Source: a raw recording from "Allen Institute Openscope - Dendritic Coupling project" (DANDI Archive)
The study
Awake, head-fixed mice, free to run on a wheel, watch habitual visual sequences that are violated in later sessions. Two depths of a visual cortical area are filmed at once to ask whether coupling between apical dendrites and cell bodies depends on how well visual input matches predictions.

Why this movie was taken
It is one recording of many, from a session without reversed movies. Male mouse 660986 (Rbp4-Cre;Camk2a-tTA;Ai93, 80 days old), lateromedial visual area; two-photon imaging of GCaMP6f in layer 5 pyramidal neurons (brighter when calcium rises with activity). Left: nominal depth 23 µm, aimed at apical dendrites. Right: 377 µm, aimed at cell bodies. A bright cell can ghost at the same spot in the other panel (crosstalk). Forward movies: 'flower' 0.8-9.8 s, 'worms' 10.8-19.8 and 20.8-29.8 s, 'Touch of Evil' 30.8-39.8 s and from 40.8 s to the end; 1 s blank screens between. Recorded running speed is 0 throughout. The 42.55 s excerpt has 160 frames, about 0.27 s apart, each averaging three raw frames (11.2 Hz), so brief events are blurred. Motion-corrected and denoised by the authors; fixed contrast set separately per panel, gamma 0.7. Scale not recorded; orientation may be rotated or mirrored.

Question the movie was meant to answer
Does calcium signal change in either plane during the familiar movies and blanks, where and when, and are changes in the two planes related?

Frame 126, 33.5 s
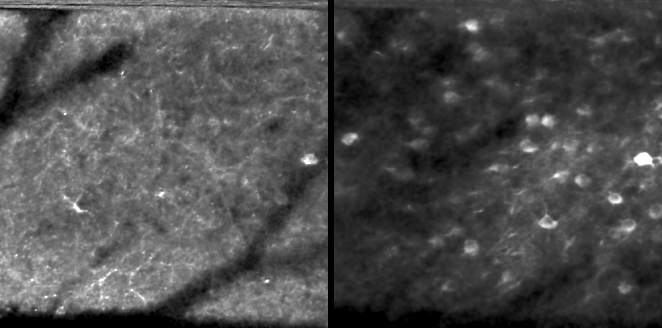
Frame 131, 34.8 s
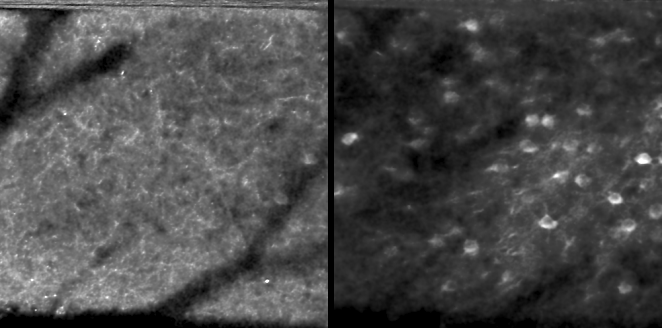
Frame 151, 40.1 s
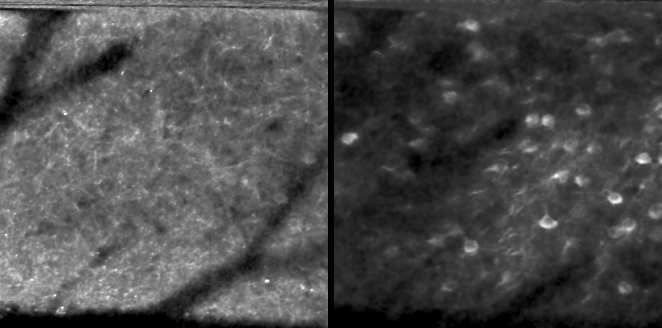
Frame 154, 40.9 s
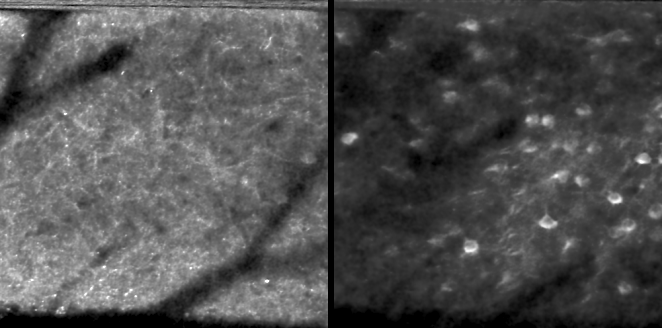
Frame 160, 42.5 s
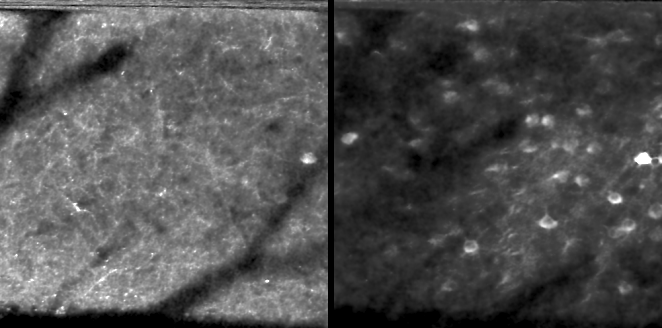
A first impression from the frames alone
One soma and the same scattered superficial neurites light together twice, about 9 s apart. Seen: the soma steps up at 33.2-33.5 s and again at 42.3-42.5 s. Both times the forked segment, the punctum and a lower-edge branch rise in the same frame, without bright deep matches. The soma's weak early rise at 41.5-41.7 s has no superficial partner. Known: back-propagating bursts and dendritic calcium spikes can link soma and tuft. Inference: this may be one neuron whose tuft is engaged only by strong bursts. Two coincidences do not prove identity; shared input to several cells also fits.

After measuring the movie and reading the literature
One cell and its distant branches fire together
In mouse visual cortex, one deep nerve cell and four scattered pieces of branch near the brain surface lit up together in all three strong bursts seen, two in this movie and one in a movie made twelve days later, so they very probably belong to one neuron.

Two tests that would settle this could not be run here: tracing the trunk in a z-stack, and following every burst through the full sessions. What follows concerns one soma and three bursts.

A layer 5 neuron's cell body and its tuft in layer 1 are hard to pair in dense tissue. The first reader saw one soma brighten twice, each time with a fork, a dot and a lower branch in the surface plane. That is confirmed. The soma's two strong bursts are at frames 125-131 and 157-160; the fork rises strongly only at 125-127 and 159-160. Four surface parts, drawn from the first burst, all exceed displaced copies at f160. Of 46 deep regions this soma follows the pattern best (0.84, next separate region 0.25). Crosstalk explains the round spot directly over the soma, not neurites 240 pixels away.

The strongest test is a movie of the same field 12 days later. The same soma bursts once, and all four parts light with it. At shifts set by anatomy alone the pattern reaches 0.40-0.52, against 0.24 for displaced copies. So the pairing holds in 3 of 3 bursts, 2 of them independent of how the parts were drawn. One neuron is the best reading, about 85%.

Several measurements pull the other way. The surface pattern is weakly raised at frames 118-124 while the soma is at baseline. The lower branches also light at times without the soma. A right-hand branch joins late or not at all here, but joined in the later burst. Shared input to several cells therefore remains possible.

The soma's weak early rise has a much weaker surface partner: at equal soma-edge brightness the pattern is 0.064 against 0.418. This fits known fading of weak somatic events towards the tuft, but it is one instance.

Could processing have made it? Averaging three raw frames, and the authors' denoising, can blur timing and hide which compartment led; they may also weaken small events, so the weak step is vulnerable. They cannot plausibly copy a signal 240 pixels across and into another plane, or do so again in a separate recording (inference). Excerpting limits the count and cuts the second burst short. Display saturation prevents ranking burst sizes.

Seen: repeated co-activation. Untested: continuity, direction of spread, and burst strength as the gate. The nearest paper opened, PMC6974354, already shows soma-tuft coupling and asymmetric loss in V1. What is left as new is one LM example, paired by activity in dense labelling and recurring after 12 days. No paper on this dataset was found.

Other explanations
1. Several neurons sharing input (about 13%). For: other tuft owners could lie outside this one plane; the weak rise at frames 118-124 lacks the soma; soma (634,188) was active just before the later burst; the right-hand branch joined in 1 burst clearly and lagged in another. Against: the same four parts in 3 of 3 bursts over 12 days, and no other deep region tracks them in either movie. Soma (634,188) peaks again at later f70, and its counterpart (613,196) at main f136, with pattern at most 0.09 and 0.06.

2. Optical crosstalk (below 2% for the four parts; near certain for the compact surface spot at (308,158)). Crosstalk copies the same coordinates; the fork is about 240 px away. Later deep spots at (508,183) and (455,265) match the superficial punctum and branch, so are probably reverse crosstalk (inference).

3. Motion, focus, flicker or display scaling (below 1%): shift at most 0.1 px, local background removed, displaced copies as null.

4. Chance (below 1%): circular shifts and displaced patterns are exceeded in both movies.

5. Tuft-first (dendritic) against soma-first (back-propagating) origin: cannot be separated at 0.27 s.

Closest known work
NEAREST: PMC6974354 (opened passages). Same: V1 layer 5 tuft branches of one neuron fire together (mean r 0.92), almost all tuft events appear in the soma, and about 40% of somatic events fade towards the tuft, depending on amplitude. Different: V1, sparse labelling with z-stack reconstruction, planes 170 um apart. LEFT AS NEW: one example in LM, dense Rbp4 labelling, planes nominally about 350 um apart, paired from activity and recurring after 12 days. The retrieved passages show no cross-day soma-tuft pairing.
- PMC10860604 (opened passages): somata and dendrites over days, not in the same neurons. It cites Beaulieu-Laroche 2019 and Kerlin 2019 (neither opened).
- PMC10192216 (opened passages): tracked dendrite segments and somata in separate planes of separate sets.
- PMC13537764 (opened passages): frontal L5 tufts and somata over days; cites Otor 2022 (not opened) for independent hemi-trees.
- PMC10153397 (opened passages): CA3 dendrites stable over days; says measurements of connected soma and dendrites have been limited to very sparse preparations.

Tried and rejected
- Branch A or B as a marker of this soma alone: rejected; both places also light without it.
- 'The surface set is silent whenever the soma is': rejected; it is weakly raised at frames 118-124 (0.093, displaced maximum 0.063).
- Adding the right-hand branch to the set: rejected. At f160 it is 0.033 (99% level 0.071), although it lit with the soma in the later movie at 0.31 (99% level 0.08).
- Ranking burst sizes from the soma core: rejected because the display saturates in both movies.
- Quoting 0.68 alone for the later movie: rejected, since that shift was fitted to the same frame; anatomy alone gives 0.40-0.52.
- AM movie control: best 0.289 over 121 shifts and 160 frames, median of per-shift maxima 0.059. A position search can therefore reach 0.29 on an unrelated field.
- Later soma's small second rise at frames 37-38 (0.091 after 0.080 at 36; noise 0.009): the pattern only declines. Too small to count as a second weak step.
- Movie preference: noticed after the fact; not claimed.

